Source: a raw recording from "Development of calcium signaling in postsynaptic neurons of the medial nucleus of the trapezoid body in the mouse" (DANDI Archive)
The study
The authors image calcium in MNTB neurons, auditory brainstem relay cells each driven by a giant calyx of Held synapse, in slices from mice aged one day to three weeks (hearing begins at about day 12). They give receptor agonists or trains of electrical stimuli and ask how calcium signalling changes with age.

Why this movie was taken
It is one of many recordings across ages and drugs; here DHPG, an agonist of group I metabotropic glutamate receptors, was applied to a slice from a female mouse at postnatal day 7. Application time and dose are not stored. Widefield GCaMP fluorescence brightens as calcium rises. Left: fluorescence, fixed contrast, not bleaching-corrected. Right: change from each pixel's level in the first 40 s, smoothed and roughly bleaching-corrected (black -5.9%, dark grey none, white +17.6%). Paired light and dark edges suggest tissue movement, slowly darkening cells may be bleaching, and horizontal bands or uniform shifts may be optical. Motion is not corrected. 0 to 595.2 s, 100 frames about 6 s apart (every second raw frame), pixels binned 4x4; scale not recorded; view may be rotated or mirrored. Not chosen for content; may be uneventful.

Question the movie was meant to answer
Does fluorescence change in MNTB cells during a recording with DHPG at this age and, if so, when, where and for how long?

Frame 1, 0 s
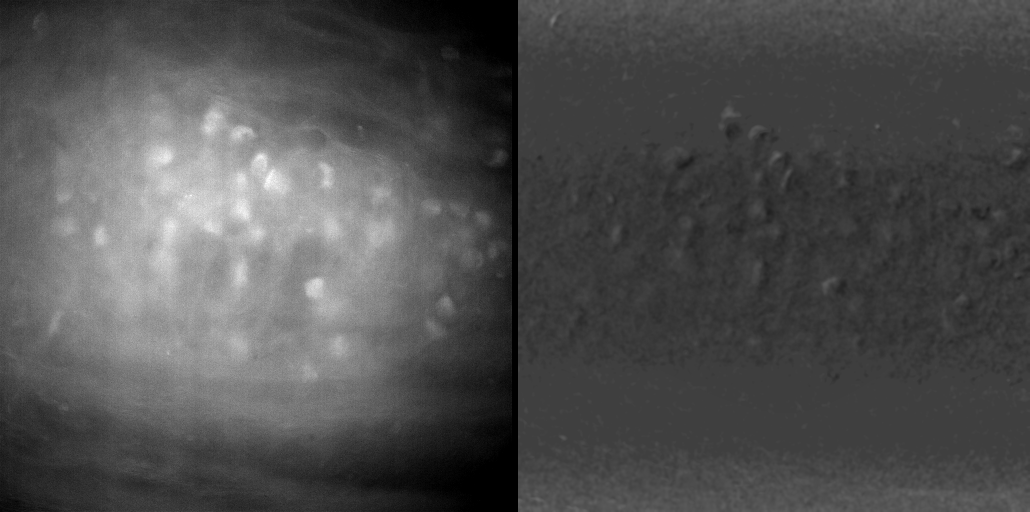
The medial nucleus of the trapezoid body (MNTB) is sitting near its resting level here, with no cell showing a clear calcium rise. Its principal neurons appear as scattered compact GCaMP-bright somata within a diffuse glow, probably neuropil and out-of-focus cells, while streaks along the nucleus's borders are probably fibre bundles. Brightness differs from soma to soma, but expression, depth and focus could explain that as easily as resting calcium.

Each mature neuron is normally driven by one calyx of Held, whose glutamate opens AMPA and NMDA receptors; the resulting spikes admit calcium through voltage-gated channels, and the neuron sends glycinergic inhibition to other auditory nuclei. At P7, before hearing, cochlear bursts drive this pathway in vivo, but slicing cuts that input off. DHPG bypasses the synapse: in other neurons, mGluR1 and mGluR5 act through Gq and phospholipase C to make IP3, which releases calcium from the endoplasmic reticulum, often followed by entry across the membrane. A response could therefore be a transient, a plateau or oscillations, and it could also arise in glia.

In the change map, somata show only faint paired light and dark edges, which fit slight tissue displacement, and the broad bands are probably optical. This is the baseline for judging DHPG.

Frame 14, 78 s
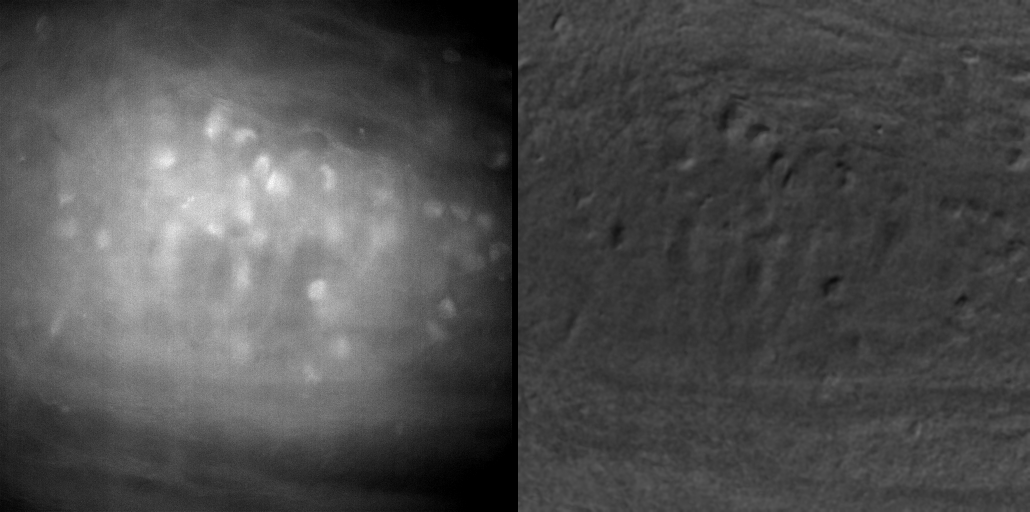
The MNTB neurons stay near rest through the first 78 s: no soma brightens as a whole, and neither the neuropil nor the fibre tracts show a spreading rise. What grows instead, from about 36 s onward, is a dark edge on the same flank of many somata, some with a lighter partner opposite. The fibre streaks bordering the nucleus develop matching relief, so the slice is drifting slowly, by about a fifth of a soma's width so far. A calcium rise would instead lift a cell body across its full area. Brief dimming of the margins, at 18 to 24, 36 and 60 s, crosses nucleus edge and fibres alike as bands, spares the nucleus's core and recovers within a sample or two, which fits an optical flicker better than cell activity.

This quiet fits neurons cut off from cochlear bursts, although brief spike-driven transients could fall between samples 6 s apart. With the application time unknown, DHPG may not yet have reached the cells, so this is not evidence that they lack functional group I receptors.

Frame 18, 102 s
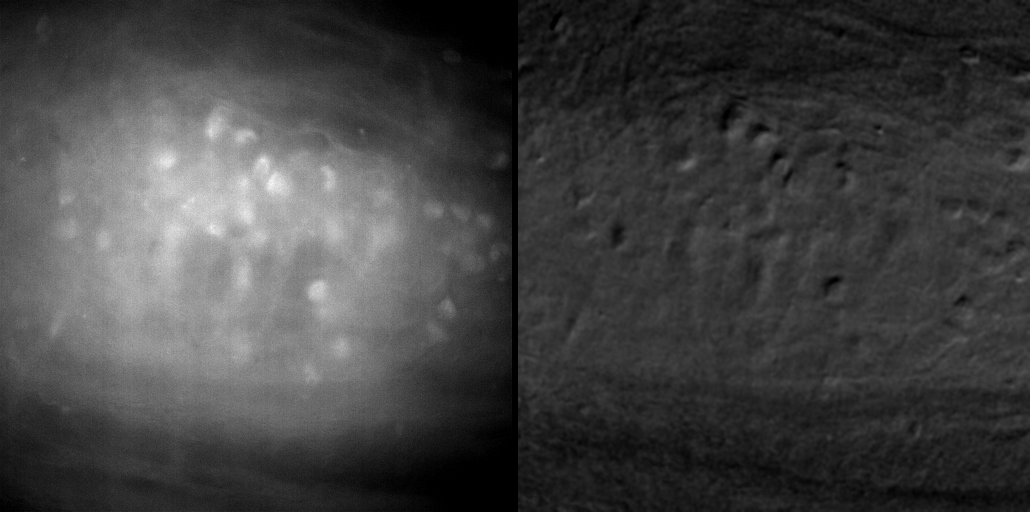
The MNTB neurons still show no calcium response between 78 and 102 s: no soma brightens across its full area, and the neuropil in the nucleus's core holds steady. The dark flanks on the somata persist and deepen slightly on the same side, which fits continued slow drift of the slice rather than calcium leaving one edge of a cell.

Two bands along the margins, covering the fibre tracts and the outer rows of the nucleus, dim at 90 s, recover by 96 s and dim again at 102 s. Cells are an unlikely cause, because both bands fall by nearly the same amount at once, over nucleus edge and tract alike, while the core does not change. Light lost evenly across the slice would have dimmed the core too, so this is probably a flicker of illumination or camera readout confined to those bands.

Store release through IP3, or the entry that follows it, often lasts many seconds in other neurons, so a strong, synchronous DHPG response should have spanned several of these samples. Its absence suggests that the drug has not arrived or that any response so far is weak or very brief.

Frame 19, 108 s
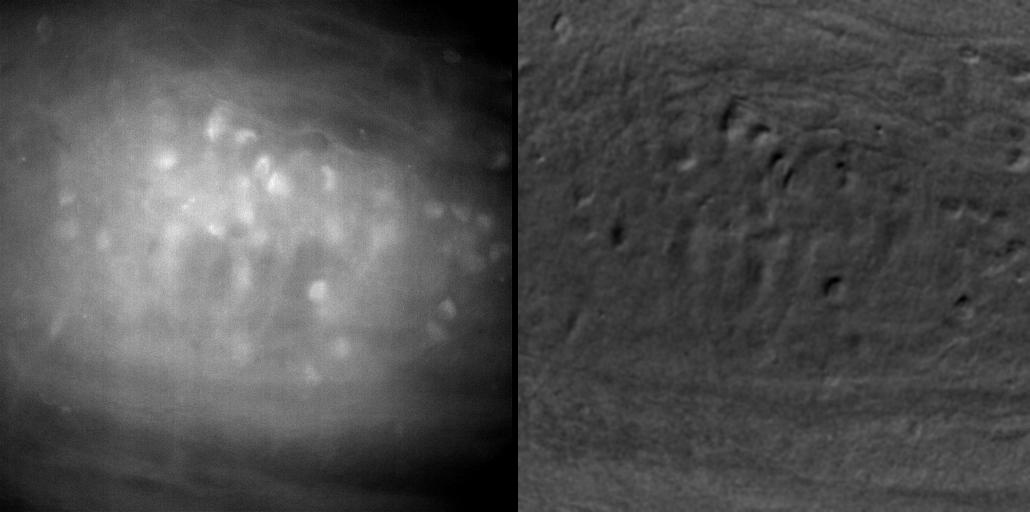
The MNTB neurons remain without a calcium response at 108 s. No soma brightens across its area, and the one-sided dark flanks, including the one on the bright isolated cell low in the nucleus, keep the same orientation, as expected from continuing slice displacement.

The bands over the tracts on both sides brighten back from their 102 s dip within one sample, while the nucleus's core does not change measurably. Fibre tracts on opposite sides are unlikely to gain calcium together and so evenly, and light added over the whole slice would have lifted the core as well. This supports a flicker confined to the bands and does not look like DHPG arriving.

One or two faint somata low in the nucleus now look slightly darker over most of their area, not just at an edge. A focus shift or bleaching could cause this as easily as a fall in resting calcium, and the change is too small to choose between them.

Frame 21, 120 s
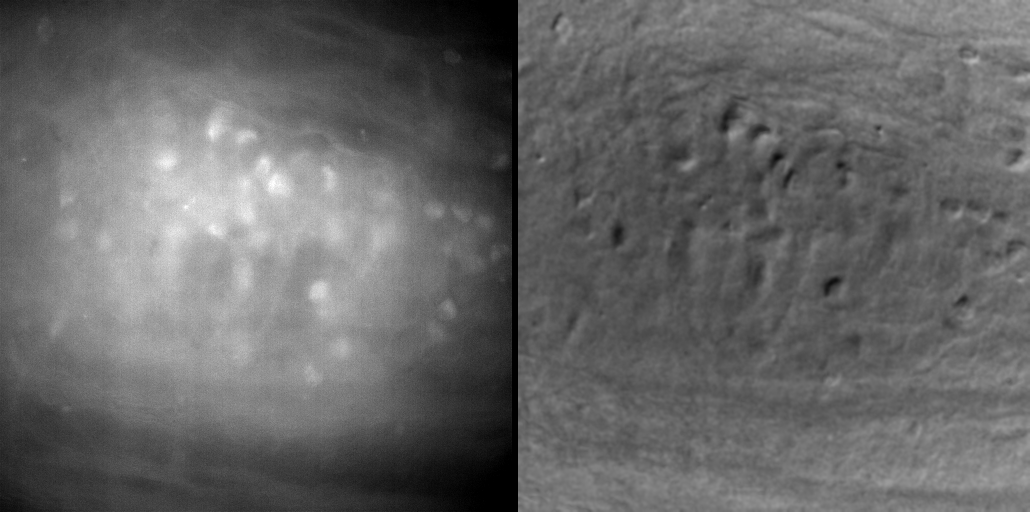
The MNTB neurons show no calcium response of their own by 120 s, although the whole slice brightens between 114 and 120 s after little change from 108 to 114 s. The nucleus gains a few percent and the fibre-rich tissue on both sides gains more, yet no soma rises above the neuropil around it, and the same one-sided dark flanks persist.

If group I receptors were releasing stored calcium in the principal neurons, their somata should stand out. Instead the fractional gain is largest where resting fluorescence is lowest, which fits light added roughly evenly across the field, perhaps stray light or a disturbance of the bath. A bath change could accompany drug delivery, but nothing here establishes that. A diffuse rise in neuropil or glia cannot be excluded from one sample, though its smooth reach into both tracts makes it less likely. Whether it persists, and whether somata follow, will help separate these explanations.

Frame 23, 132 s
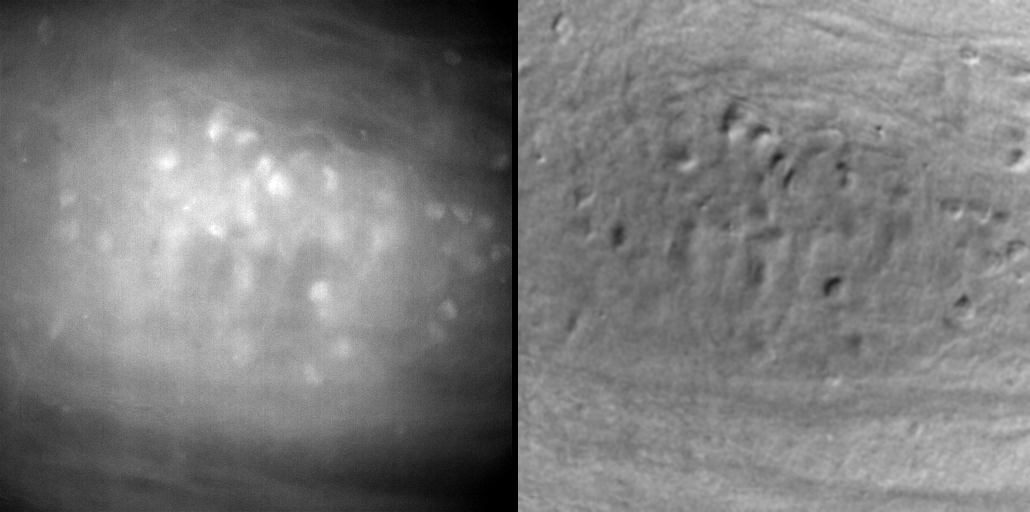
The MNTB principal neurons still give no calcium response of their own between 120 and 132 s, but the slice-wide brightening roughly doubles and holds. The nucleus makes most of this gain by 126 s, and the bands over the tracts catch up by 132 s. Since 114 s the nucleus has gained about 58 camera counts in its brightest and its dimmest parts alike, and the tracts have gained almost exactly as much. Calcium acting through GCaMP should add most where the indicator is abundant, so light added evenly over the field fits better. The larger fractional gain of the tracts follows from their low resting fluorescence.

Unlike the earlier band dips, this rise covers the whole field and has lasted at least 12 s, so momentary flicker does not explain it. A change of bath solution is one possible source, but drug delivery is not recorded. A DHPG-driven rise in glia or neuropil remains possible only if it were equal in tracts and nucleus.

Several faint somata lose contrast against their neuropil. Added light alone would not shrink that difference, so they are probably drifting out of focus.

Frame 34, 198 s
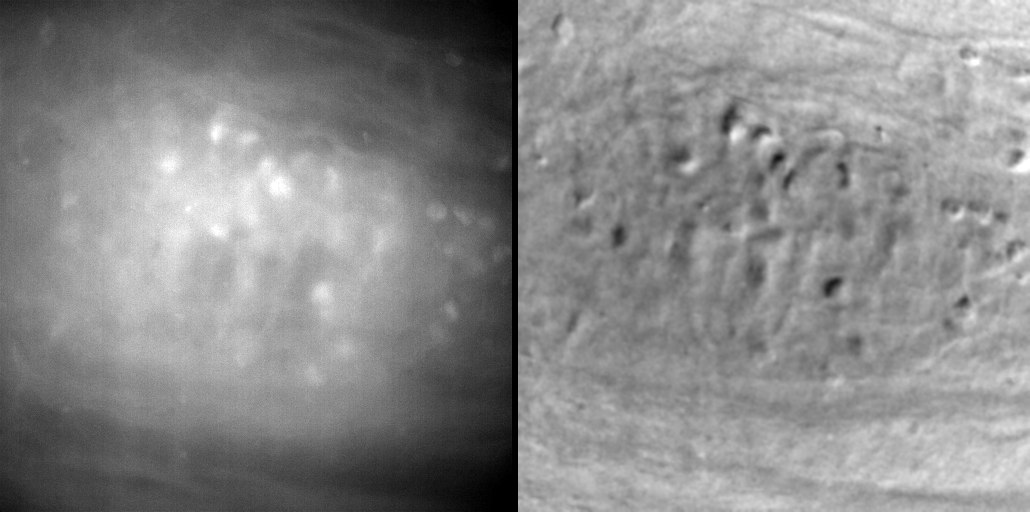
The MNTB principal neurons still show no DHPG-like calcium response between 132 and 198 s. No soma rises across its full area, and no transient, plateau or oscillation appears in any cell at this sampling. The bright somata keep moving toward the side opposite their dark flanks, by nearly a fifth of a soma's width here, and many lose contrast and blur, as expected if the slice is also leaving the focal plane. A small fall in calcium could be hidden in this, but focus changes are enough to explain it.

The brightening that began at 120 s persists. After a small dip at 138 s it climbs slowly, by about 13 counts in the nucleus and 16 in the tracts, a similar absolute gain, although the tracts look stronger as a fraction of their low baseline. That again fits added light better than calcium in cells rich in GCaMP. Slow glial or axonal calcium remains possible, but no cell or process leads the rise. If DHPG has arrived, any somatic response is too small or brief to see here.

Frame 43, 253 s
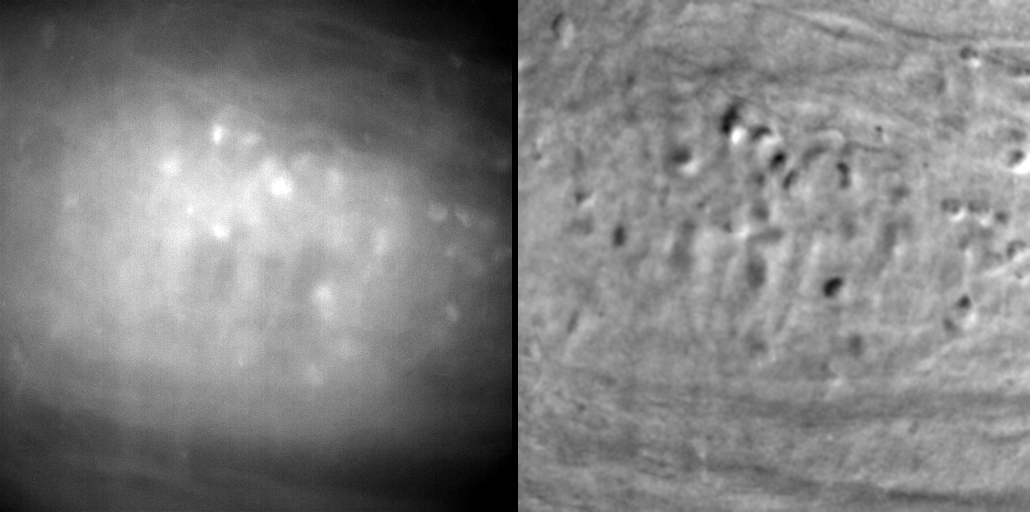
The MNTB principal neurons still give no calcium response between 198 and 253 s: no soma brightens across its full area, and none shows a transient or plateau at this sampling. The slice keeps drifting at much the same rate. The isolated bright cell moves by another eighth of a soma's width and blurs, while its dark mark stays where the cell sat at baseline, so the fixed mark does not mean that the tissue is still.

The field-wide brightening persists and creeps up to its highest level so far, with no soma ahead of its surroundings. On top of it, the bands over the tracts dim by 228 s, recover by 240 s and drop again by 253 s, while the nucleus's core changes little. Axons or glia would have to switch together on both sides within seconds, so the earlier optical flicker is the better explanation for these dips.

If DHPG has arrived, any store release in these P7 neurons is weak, brief or hidden in this widefield glow; if not, the cells are simply at rest.

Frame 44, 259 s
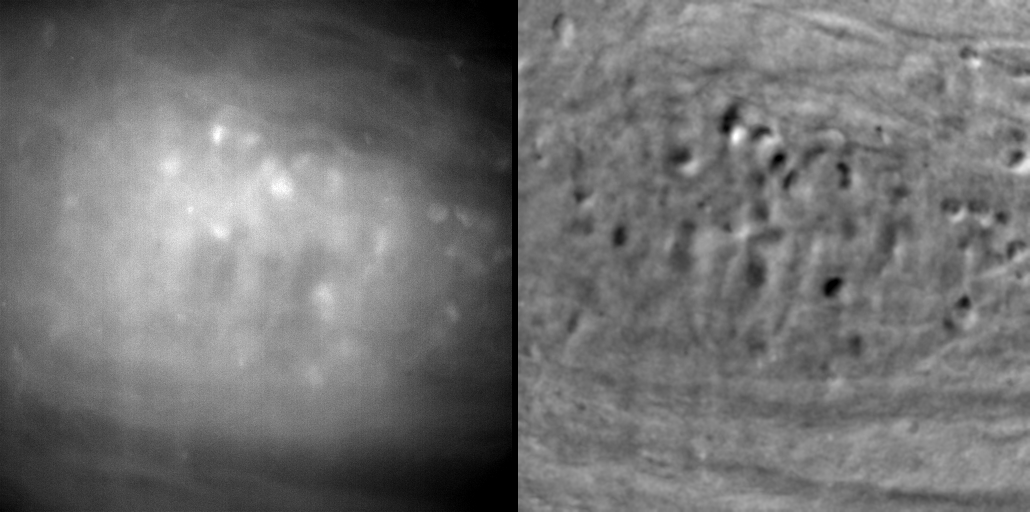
The MNTB principal neurons still show no calcium rise at 259 s. Instead, the neuropil and somata across the nucleus dim together by 3 to 4% within one sample, while the fibre-rich tissue on both sides holds steady.

The steadiness of the tracts is probably misleading. Their bands had just dipped by about 46 counts at 253 s, and recovery from such a dip would cancel the 43 counts lost by the nucleus. On that reading the whole field dims, undoing about half of the brightening that began at 120 s, with somata and neuropil falling together. A real fall in resting calcium confined to the nucleus is the alternative, but somata, neuropil and whatever glia contribute to the glow would all have to fall in one step, and no cell leads. One sample cannot settle it; a matching drop in the tracts would favour the loss of added light.

The dark marks keep their size and orientation, and drift within one sample is too small to matter.

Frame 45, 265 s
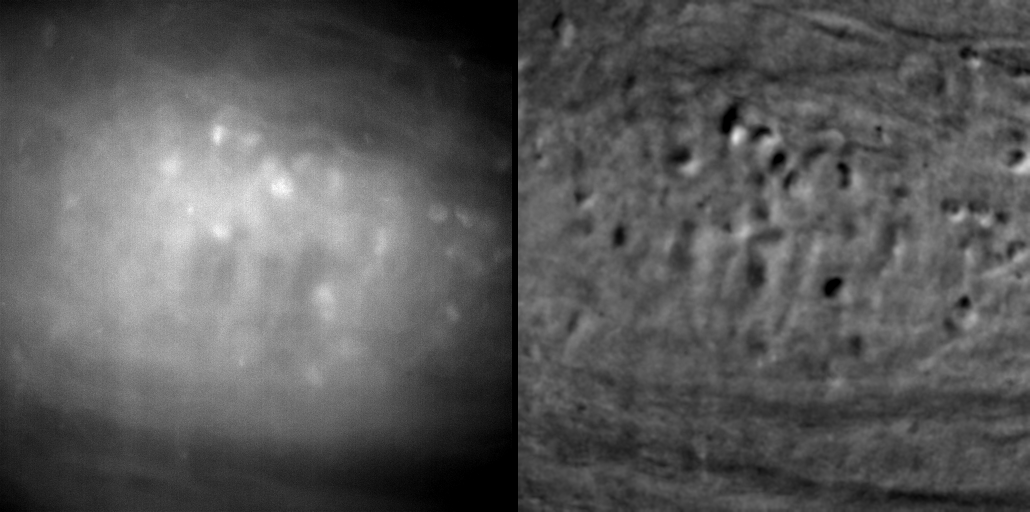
The MNTB principal neurons still give no calcium response at 265 s. The fibre-rich tissue on both sides of the nucleus, which held steady at 259 s, now dims by several percent within one sample, while the nucleus falls a little further. No soma rises or falls apart from its neuropil.

Taken from 253 s, nucleus and tracts have lost nearly the same amount of light, about 59 and 54 counts. The brightening that began at 120 s is therefore ending over the whole field, after roughly 140 s, as evenly as it started. This weakens the fall in resting calcium considered at 259 s: dim tracts and GCaMP-rich nucleus would have to lose the same absolute signal together. A bounded episode of added light, perhaps accompanying a solution change, fits both its onset and its end, but nothing in the recording names the source. Whether DHPG was present during it is unknown. If it was, the principal neurons gave no sign of a strong, shared calcium rise.

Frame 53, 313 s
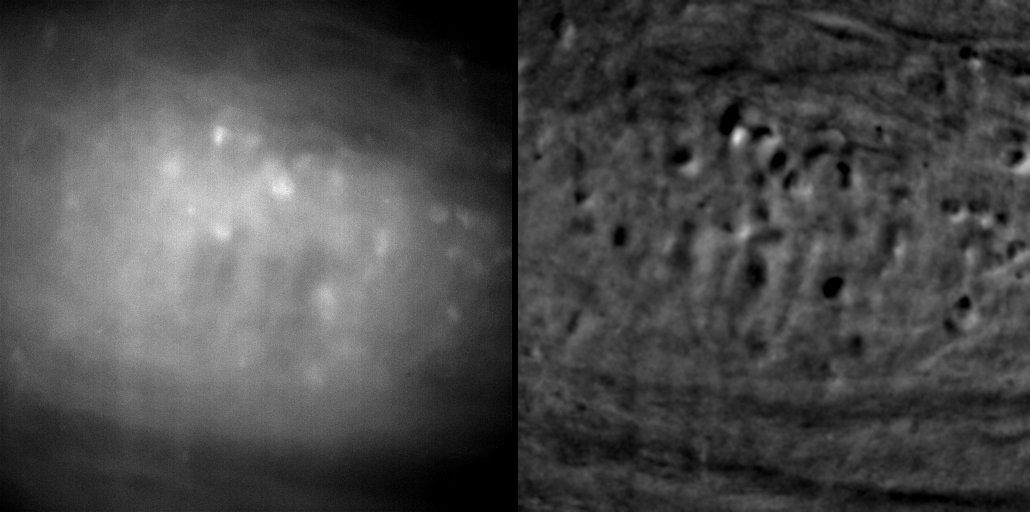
The MNTB principal neurons still give no calcium rise between 265 and 313 s: no soma brightens across its area, and none shows a transient, plateau or oscillation at this sampling. The nucleus completes its return, sinking until about 289 s to slightly below its level just before the brightening, then holding flat. From 247 to 277 s its bright and dim parts lost the same amount of light, about 76 counts, so the loss does not follow where GCaMP is abundant. It looks like the tail of the same field-wide episode, not a fall in resting calcium.

The bands over the tracts flicker on top of this, low at 283 s, higher at 289 and 307 s and low again at 313 s, while the nucleus's core stays level after 289 s.

Several faint somata darken more than their surroundings. The slice is still drifting and the isolated bright cell has moved and blurred further, so displacement and defocus probably explain this, with bleaching adding to it. Nothing resembles the store release expected of DHPG.

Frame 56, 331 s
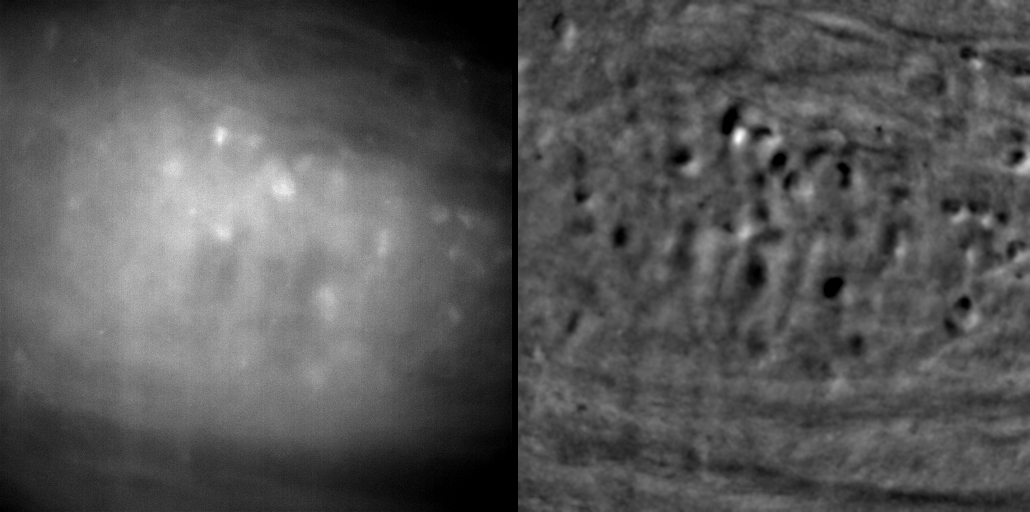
The MNTB principal neurons still give no calcium response between 313 and 331 s: no soma rises above its neuropil, and none shows a transient or plateau at this sampling. The bands over the fibre-rich tissue recover from their 313 s dip, mostly by 325 s, while the nucleus's core barely changes until a gain of less than 1% at 331 s. Somata and neuropil share that small gain and no cell leads, so optical flicker remains more likely than a glial or neuronal response to DHPG.

With the field-wide brightening over, the nucleus is close to the level it had before 120 s, apart from slow fading. If that brightening accompanied drug delivery, no slow or delayed rise has followed it yet. The isolated bright cell lies beside its dark mark, and a faint soma near the middle of the nucleus stays darker over most of its area. Both fit the slow drift and defocus already under way, and neither shows a resting calcium shift.

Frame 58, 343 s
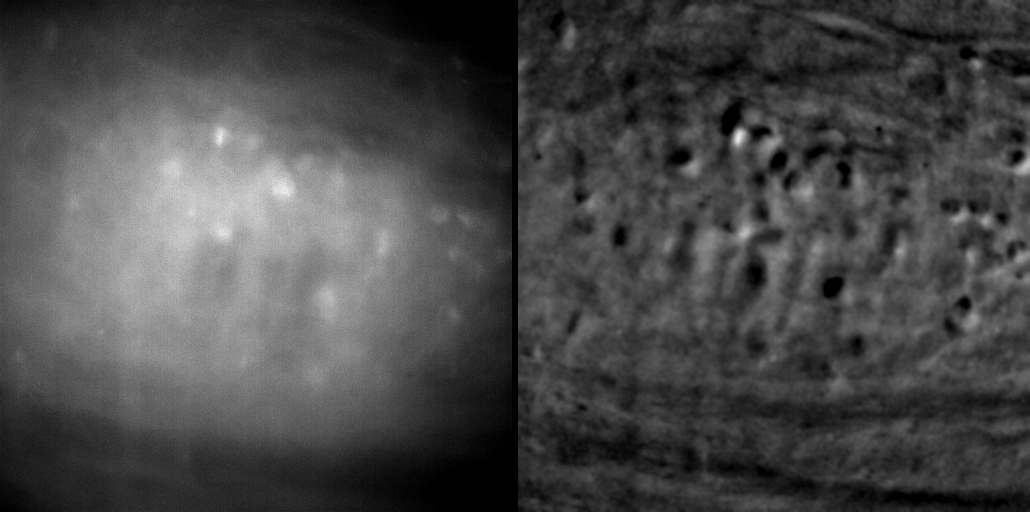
One cell at the border of the nucleus now brightens alone. A faint soma-sized patch beside the small bright soma there gains about 1% of the local fluorescence between 331 and 337 s and keeps it at 343 s, while its neighbours do not change. Drift would pair a light edge with a dark one, and added light would lift the neighbours too, so a calcium rise in a neuron or glial cell lying partly out of focus is the likeliest cause. It could be a DHPG response or spontaneous activity; with one cell and no application time, the movie cannot say which. A particle passing over the slice is a weaker alternative.

The other principal neurons stay without a visible response: no soma rises across its area. The bands over the tracts dim by 343 s while the nucleus's core hardly changes, again in step on both sides. That belongs to the irregular optical flicker, and gives no evidence of slow cycling by axons or glia.

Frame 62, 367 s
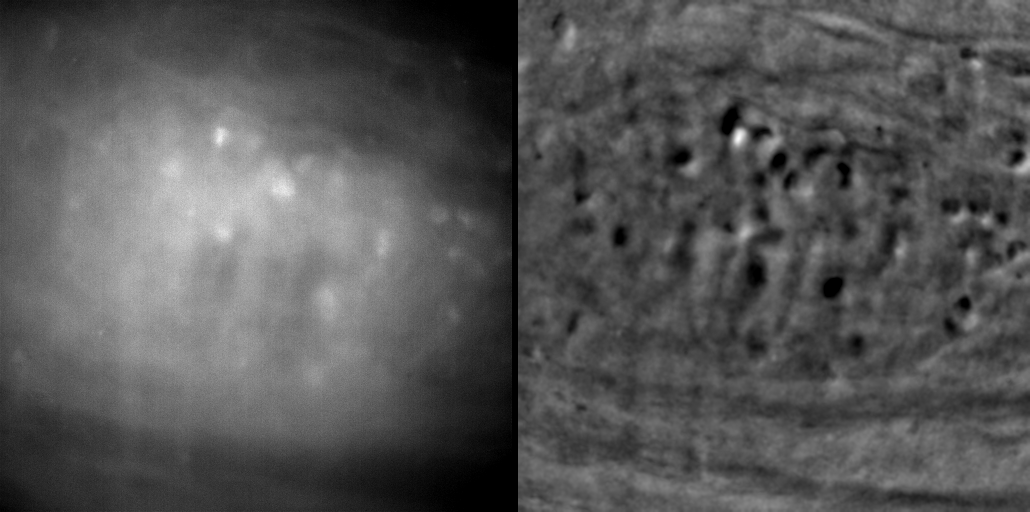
The lone active cell at the nucleus's border ends its rise: the patch stays bright through 355 s and is back at its earlier level by 361 s. It was therefore raised for roughly 18 to 30 s, switching on and off within one sample each time with a nearly level top between. A lasting calcium plateau from repeated firing, store release or entry could produce this in a neuron, and a glial event could look similar. The patch is too faint to identify the cell.

The other principal neurons show no such change between 343 and 367 s. The bands over the tracts recover slightly at 349 s, dim through 355 and 361 s and brighten by several percent at 367 s, while the nucleus's core moves by less than 1%. The spacing is irregular and both sides move in step, so optical flicker remains the likeliest cause.

Whether DHPG has reached these P7 neurons remains unknown. No synchronous store release is visible, only this one cell.

